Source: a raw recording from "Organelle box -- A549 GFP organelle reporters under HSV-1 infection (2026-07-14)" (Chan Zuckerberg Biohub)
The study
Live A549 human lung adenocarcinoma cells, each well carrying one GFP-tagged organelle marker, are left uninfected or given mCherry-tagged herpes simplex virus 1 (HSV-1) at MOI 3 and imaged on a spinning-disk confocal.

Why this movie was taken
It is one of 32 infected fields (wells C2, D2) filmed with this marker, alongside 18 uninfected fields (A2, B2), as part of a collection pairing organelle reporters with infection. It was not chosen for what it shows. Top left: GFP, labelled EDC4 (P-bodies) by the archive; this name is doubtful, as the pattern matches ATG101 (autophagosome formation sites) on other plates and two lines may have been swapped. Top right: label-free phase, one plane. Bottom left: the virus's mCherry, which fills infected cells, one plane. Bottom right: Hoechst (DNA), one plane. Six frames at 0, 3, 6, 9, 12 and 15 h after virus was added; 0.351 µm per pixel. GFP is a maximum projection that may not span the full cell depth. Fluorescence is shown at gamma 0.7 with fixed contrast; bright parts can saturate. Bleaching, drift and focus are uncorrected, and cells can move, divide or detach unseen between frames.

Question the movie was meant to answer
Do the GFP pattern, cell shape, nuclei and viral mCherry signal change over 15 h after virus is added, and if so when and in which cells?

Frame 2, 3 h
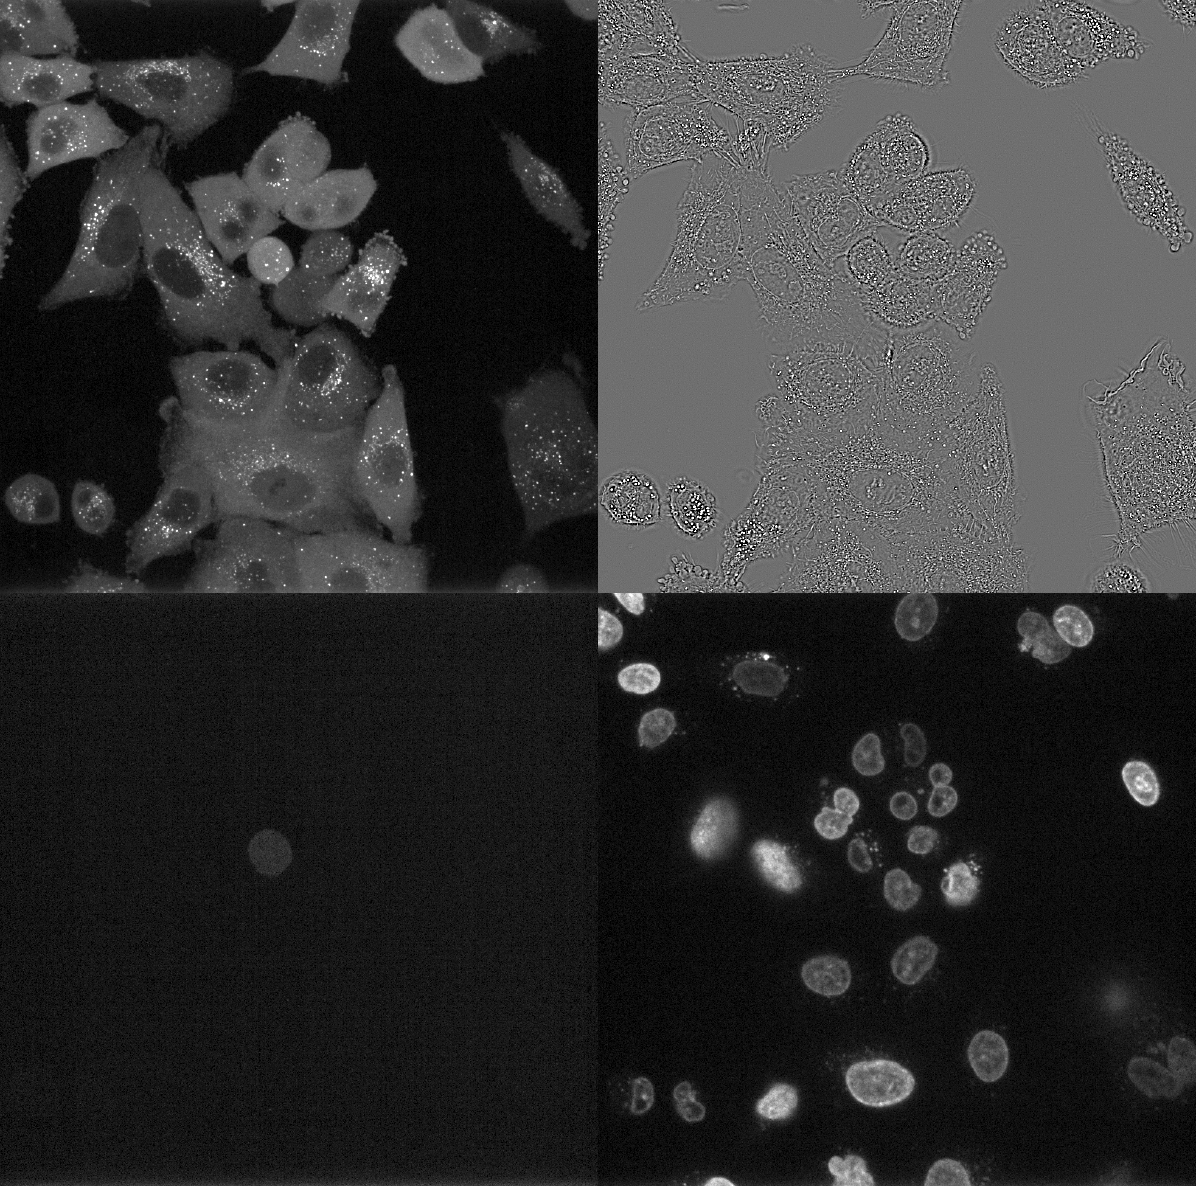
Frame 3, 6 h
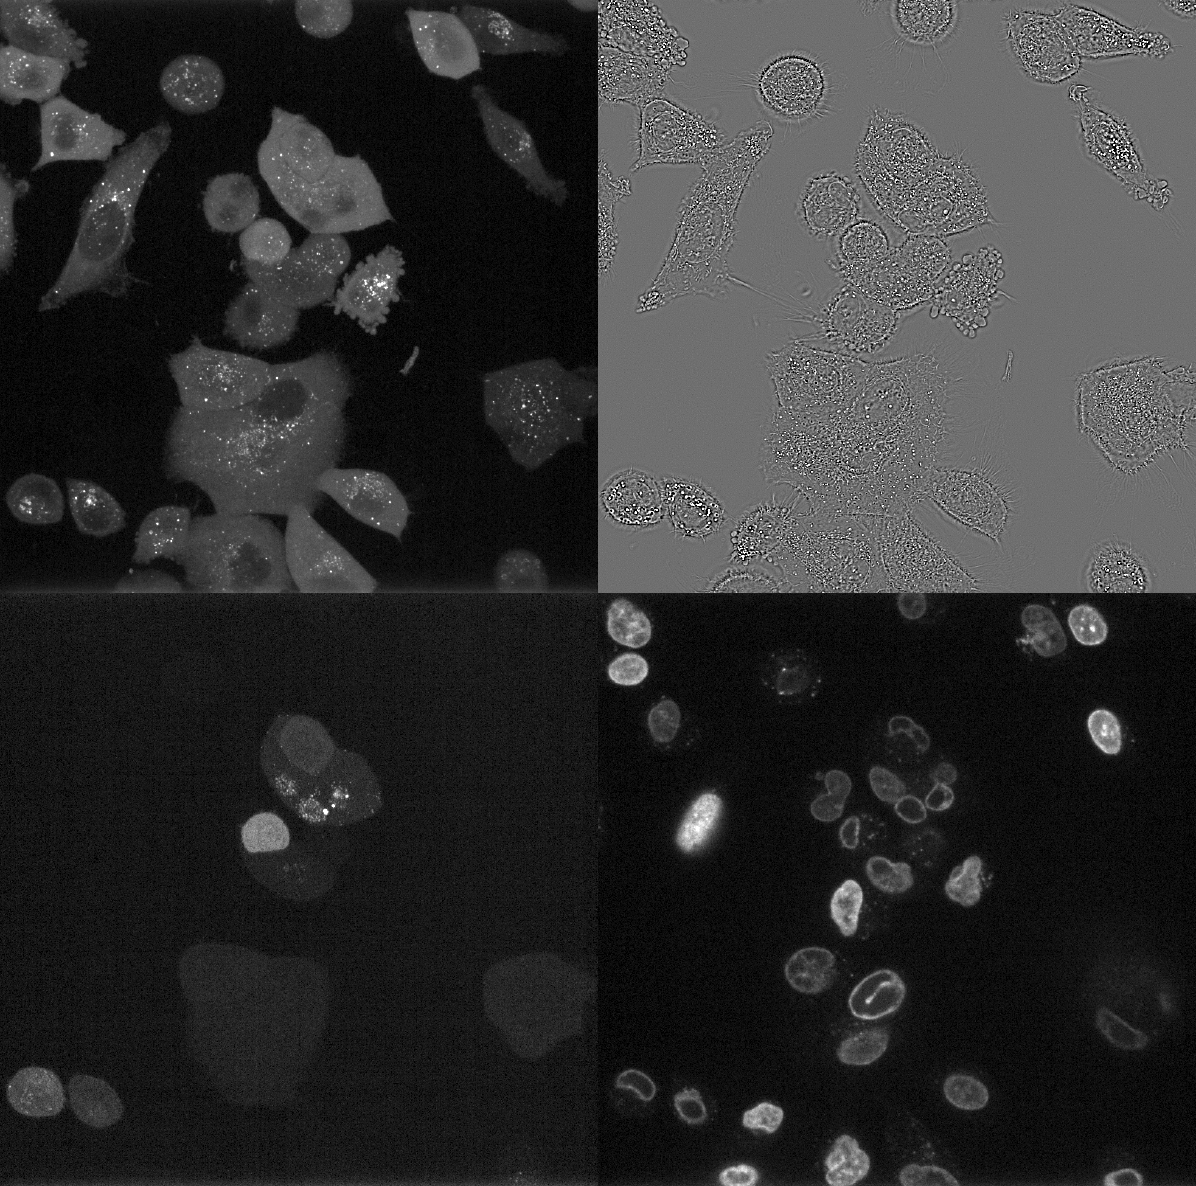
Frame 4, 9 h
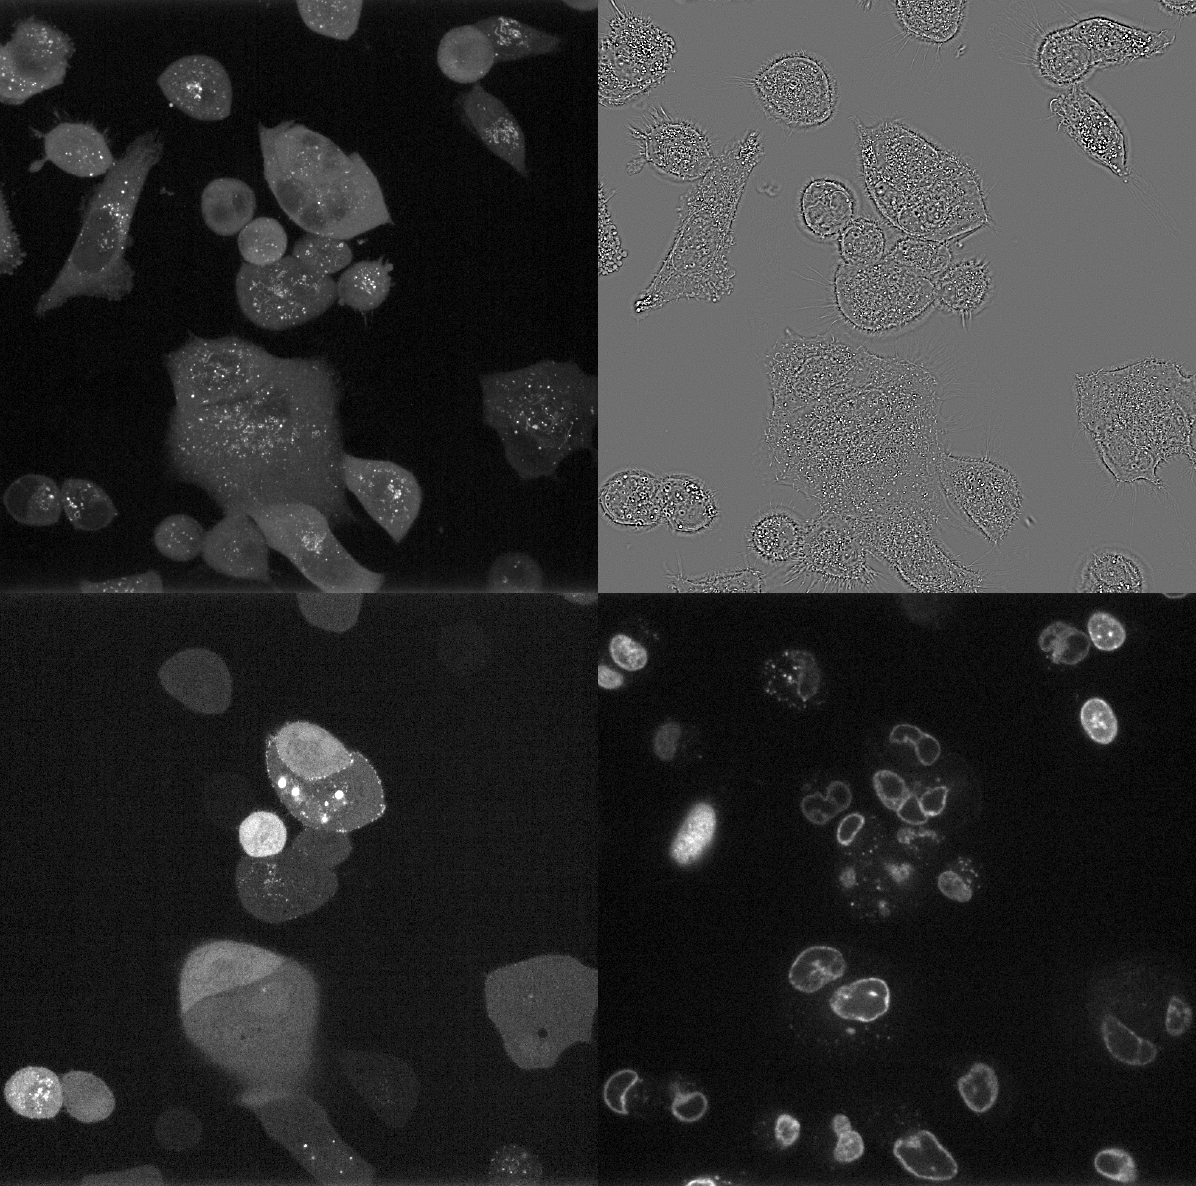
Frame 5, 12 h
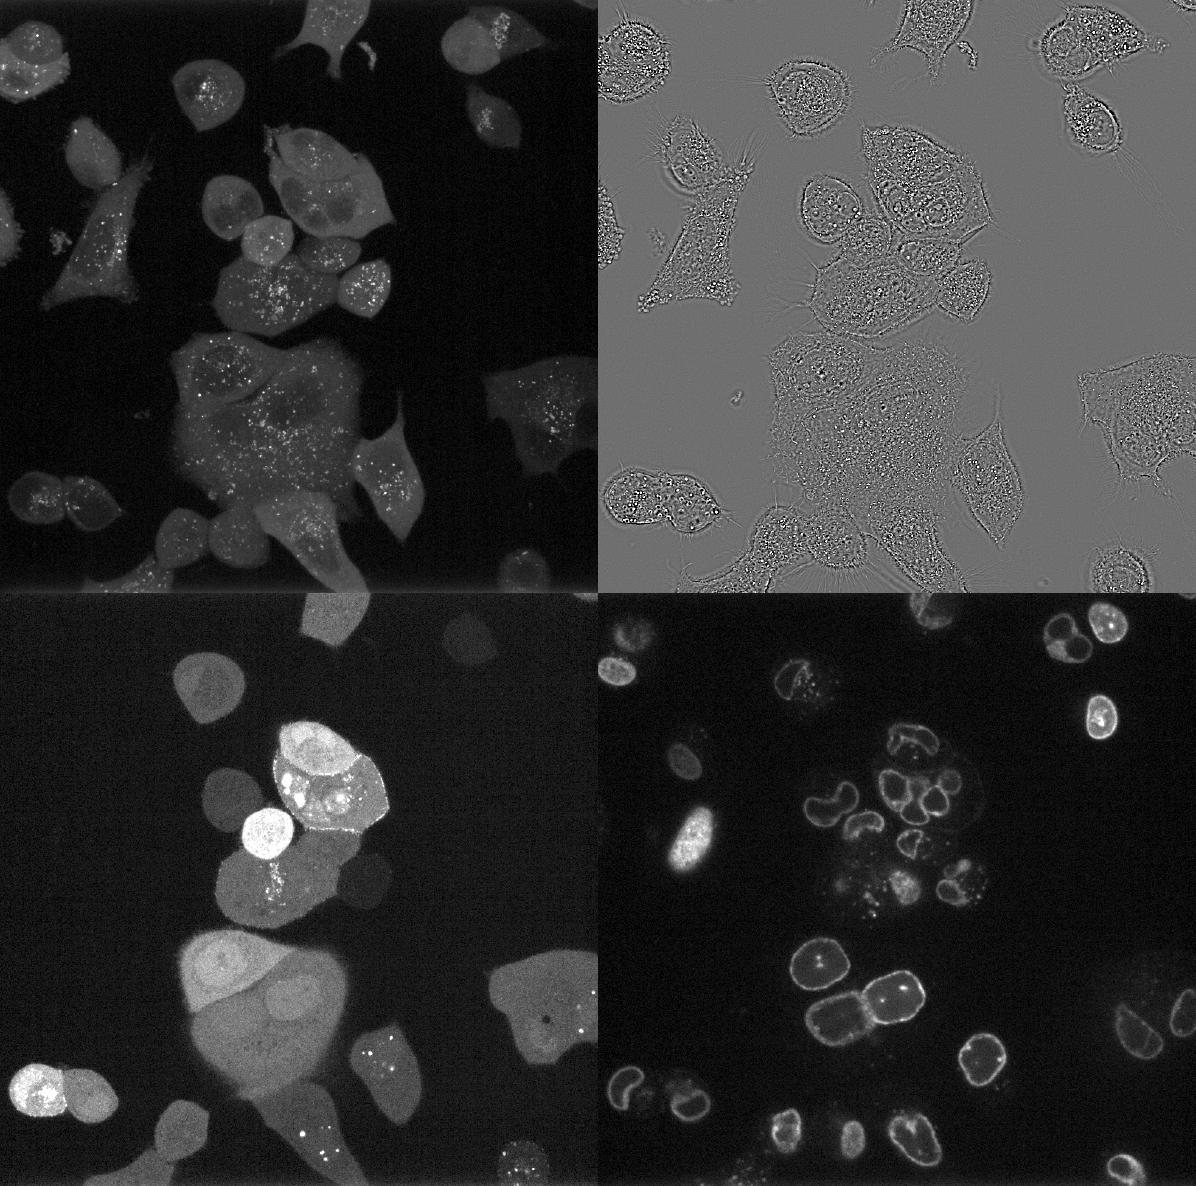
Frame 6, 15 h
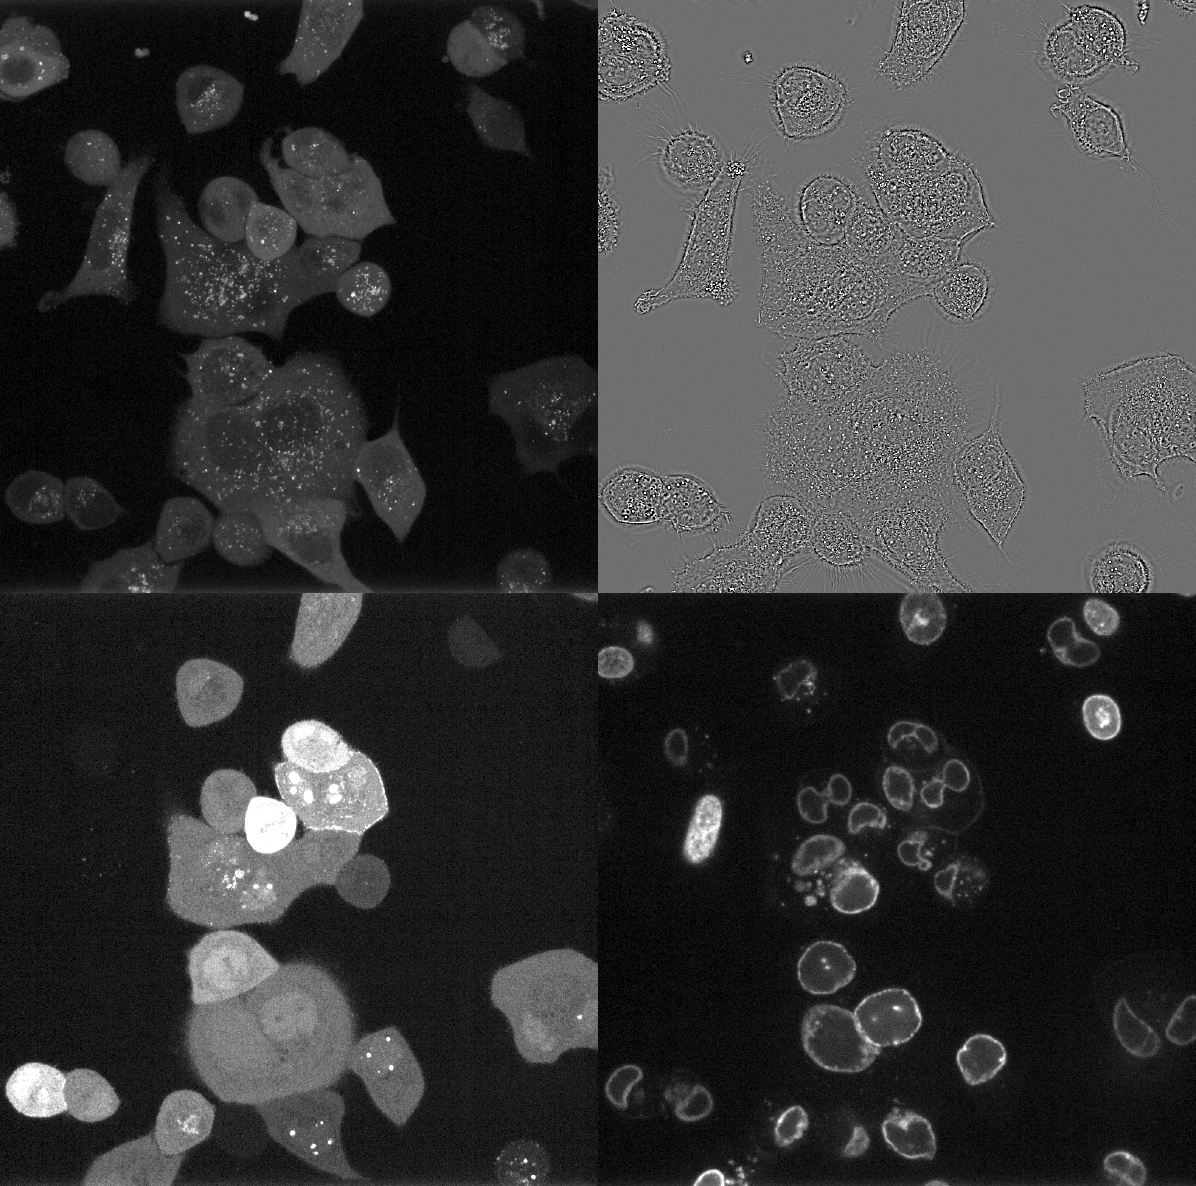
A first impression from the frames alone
MCherry nuclear bodies form in dim cells and not in the brightest ones, so they do not track reporter level. Seen: at 6 h the lower cell of the upper pair is barely positive in its cytoplasm yet has bright mCherry dots inside its nuclei. The first positive cell is far brighter and evenly filled, with no comparable dots. By 12-15 h the lower-right and right-edge cells carry a few discrete nuclear spots at moderate diffuse signal, while the brighter large lower cells stay mostly smooth. Inference: simple concentration-driven aggregation of a tagged protein predicts the opposite order. The bodies may mark a separate stage or outcome of infection, a second mCherry-bearing product, or virus variants in the stock. Saturation could hide dots in the brightest cell at late times, but not at 3-6 h.

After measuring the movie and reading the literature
Viral nuclear dots are not limited to dim cells
In herpes-infected cells the red viral label often gathers into bright dots inside the nucleus; single examples look as if only dim cells do this, but across four infected fields dotted cells were not dimmer than smooth ones, and very bright cells hide dots of ordinary size.

The reader saw a barely red cell with bright red nuclear dots beside a much brighter smooth one. For those cells it is real: at 6 h the lower pair cell has diffuse 68 and a spot of 625, the first positive cell 362 and no spot. The larger dots lie inside the ring of displaced chromatin that marks an infected nucleus. Such bodies appear in all three other infected fields and not in the uninfected one.

The general rule does not hold. Of 92 measurable cells in four infected fields, 31 were spotted, and they were not dimmer than smooth cells (225 vs 158, p=0.39). Among 14 cells ending very bright, 4 were spotted at some time, against 36 of 85 others (p=0.39). No cell above 450 scored in the final frame, but spots of amplitude 300 pasted into such cells were never recovered, so the gap is largely blindness. Up to 300, spot frequency rises with diffuse signal, though part of that rise comes from my threshold, and it flattens when spots must exceed the diffuse level. Relative contrast falls with brightness (rho -0.38), which explains the reader's impression.

Does the state of the nucleus decide? Suggestive only. Below 300, 19 of 30 cells with marginated chromatin were spotted against 2 of 17 without, but this weakens at stricter cut-offs and is not significant once diffuse level is held roughly constant (p=0.12). I do not claim that stage rather than level controls the dots.

The reader is right on a narrower point: level alone does not decide. In the same low range 25 cells were spotted and 71 not, and 14 marginated cells never scored. Variation between cells, a mixed stock or missed planes could each explain this.

Could the data format produce it? The mCherry is one plane, not a projection, sampled every 3 h. That cannot create nuclear bodies, but can hide them: 9 of 45 spotted frames were unspotted 3 h later. Fixed contrast, gamma, saturation and downsizing add masking in bright cells. Tracks were automatic and checked by eye only in examples.

The tag is unnamed. Nuclear aggregates of fluorescent VP26 are known in PMC3432071 and reviewed in PMC4664988. A structural fusion is the simplest account, inferred and untested. A z-stack, the construct and VP5/ICP8 staining would decide. The practical lesson is modest: this reporter does more than fill cells.

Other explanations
1. Two mCherry products or a mixed stock (fusion plus free or cleaved mCherry): about 20%. For: smooth and spotted cells coexist in the range 15-130 (25 spotted, 71 not); 14 marginated cells never scored spotted. Against: of 52 cells smooth in that range and followed for at least 3 positive frames, 11 spotted later, and 9 transitions lost spots; edge signal does not separate the groups (0.345 vs 0.319, p=0.20). Not testable without sequence or staining.
2. Single plane and masking as the whole explanation: about 15%, and a proven contributor. For: spots vanish between frames. Against: C2 field 5 cells 11 and 15 were smooth at 112-148, where injection recovers spots of 300, but only in one plane.
3. Concentration-driven aggregation alone: about 10%. For: absolute spot peak and, by most definitions, spot frequency rise with diffuse level. Against: strong bodies at diffuse 38-83 while another cell at 362 is smooth; the trend flattens under a contrast criterion.
4. Noise or bleed from GFP: rejected. Control peaks 25-33 vs spots of 500-670; the larger mCherry bodies are nuclear, GFP puncta mostly cytoplasmic, by eye.

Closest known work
PMC3432071 is the nearest (passages read): HSV-1 with fluorescent VP26 forms nuclear aggregates containing VP5 and VP26, depending on the tag, position, cell type and progression of infection. Same: nuclear bodies and cytoplasmic puncta. Differs: known tag; the passages read do not plot bodies against diffuse level in live single cells. Left as new: only that descriptive comparison in this dataset, with an unknown tag.
PMC4664988 (passages read): review; 'assemblons' are dead-end capsid-protein aggregates related to fusion expression and dimerisation; also warns of recombination between fluorescent-protein genes, a route to rival 1.
PMC10901367 (passages read): mCherry-VP26 dual reporter HSV-1, variable single-cell timing; no nuclear-body analysis in the passages read.
PMC6570482 (passages read): ICP4 goes from diffuse nuclear to foci to cytoplasm with stage; different protein.
PMC9431706 (passages read): has both mCherry-UL25 fusion and free (nuclear-tagged) mCherry viruses.
PMC3116869 (abstract only): VP26-mRFP accumulates in infected nuclei.

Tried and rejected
Inverse relation of spotting and level: not found. Masking: tested by injection, large above 450. Spotting at low level as a predictor of final brightness: none (176.7 vs 178.3, p=0.83). Rim as a class marker: no difference. My first claim that bodies follow infection stage rather than brightness: withdrawn, because it is sensitive to the cut-off and not significant after stratifying by level. Early labelled particles: 0-9 detections per frame at 0-3 h vs 0 in the control, too few. Checks failed on image format and were rerun.

